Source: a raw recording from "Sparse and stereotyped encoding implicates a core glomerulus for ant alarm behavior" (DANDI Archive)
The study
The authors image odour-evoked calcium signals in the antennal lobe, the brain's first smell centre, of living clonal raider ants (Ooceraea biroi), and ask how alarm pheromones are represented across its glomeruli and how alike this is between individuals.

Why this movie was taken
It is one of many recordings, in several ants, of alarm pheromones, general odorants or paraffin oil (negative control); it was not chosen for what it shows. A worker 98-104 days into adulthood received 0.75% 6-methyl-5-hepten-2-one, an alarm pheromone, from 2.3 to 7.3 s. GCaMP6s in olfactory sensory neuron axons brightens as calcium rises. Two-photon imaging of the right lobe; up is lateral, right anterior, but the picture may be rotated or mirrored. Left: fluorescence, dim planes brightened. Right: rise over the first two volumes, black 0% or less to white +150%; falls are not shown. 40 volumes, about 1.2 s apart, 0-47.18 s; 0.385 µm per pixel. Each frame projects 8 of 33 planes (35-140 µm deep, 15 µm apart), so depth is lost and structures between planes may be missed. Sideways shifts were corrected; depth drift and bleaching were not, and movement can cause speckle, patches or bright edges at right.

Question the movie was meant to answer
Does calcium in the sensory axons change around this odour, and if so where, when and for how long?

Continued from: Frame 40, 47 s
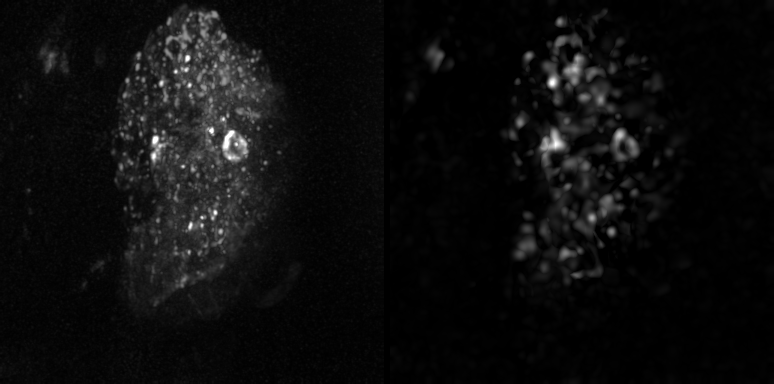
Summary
In the antennal lobe, odour-driven spikes in sensory axons open calcium channels at their terminals, triggering transmitter release. GCaMP6s reports that calcium, while the lobe's output neurons stay unseen. At 0 s the axons were at rest, and the first two volumes set the baseline. At about 2 s, as the alarm pheromone arrived, axon puncta rearranged, most likely because the imaged depth shifted. A modest, patchy rise spread through the lobe by 4 s, weakened by 7 s and returned by 10 s. From about 8-10 s, just after the odour ended, a ring of axons in mid-lobe, probably the rim of one glomerulus, brightened in place. It climbed until about 25-29 s and was still bright at 47 s. Around it, the lateral cluster fluctuated with the whole lobe: strong at 25-30 s, halved at 31 s, strong at 36 s and halved again at 39 s. Axon outlines changed with these swings, which favours movement over firing. A posterior group rose at 34 and 36 s and stayed raised from 40 s, as the lobe reached a new depth.

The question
Probably yes, in one glomerulus, but late and not proven. The mid-lobe ring begins to brighten about 6 s after odour onset, gains roughly half again in brightness relative to its surroundings by 25-29 s, and lasts to the end of the recording. It keeps its outline through several depth changes, and at 21 s it is about a quarter brighter than it was between 5 and 8 s, although the axons around it lie in a similar slice. It brightens in the same way after this odour in another recording of this ant, and a structure at the matching place does so in two other ants; it does not after 4-methyl-3-heptanol in this ant. The widespread rise from about 2 s is different: it starts with rearranged puncta and swings with depth, so it is mostly movement. A strong, widespread response locked to the odour is not evident, which fits the sparse responses to alarm pheromones reported in this species (PMC11265976). A weak response during the odour, or a fall in calcium, could have been missed.

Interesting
1. The mid-lobe ring, about 10 µm across, starts late and outlasts the odour by 40 s. It could be sustained firing in one glomerulus, odour lingering on the antenna, slow calcium clearance, or a gradual change of slice. Confidence that it is calcium is moderate; confidence about the delay is low. Finely spaced planes, a calcium-independent marker and paraffin oil trials in the same ant would separate these.

2. The lateral cluster repeatedly brightens and fades in place long after odour. Spontaneous firing is possible, but it rises and falls with the whole lobe as axon outlines change, which makes movement likelier. Confidence in calcium entry is low. Faster single-plane imaging with a reference fluorophore, including without stimulation, could test it.

3. The first abrupt rearrangement falls near pheromone onset and recurs at the same moment in this ant's other recordings and in other ants, so it is not coincidence. The ants may react to the odour or its delivery, or the imaged depth may settle after recording starts. Comparing odour, paraffin oil and no-stimulus trials, with odour onset delayed and video of the ant, would test this.

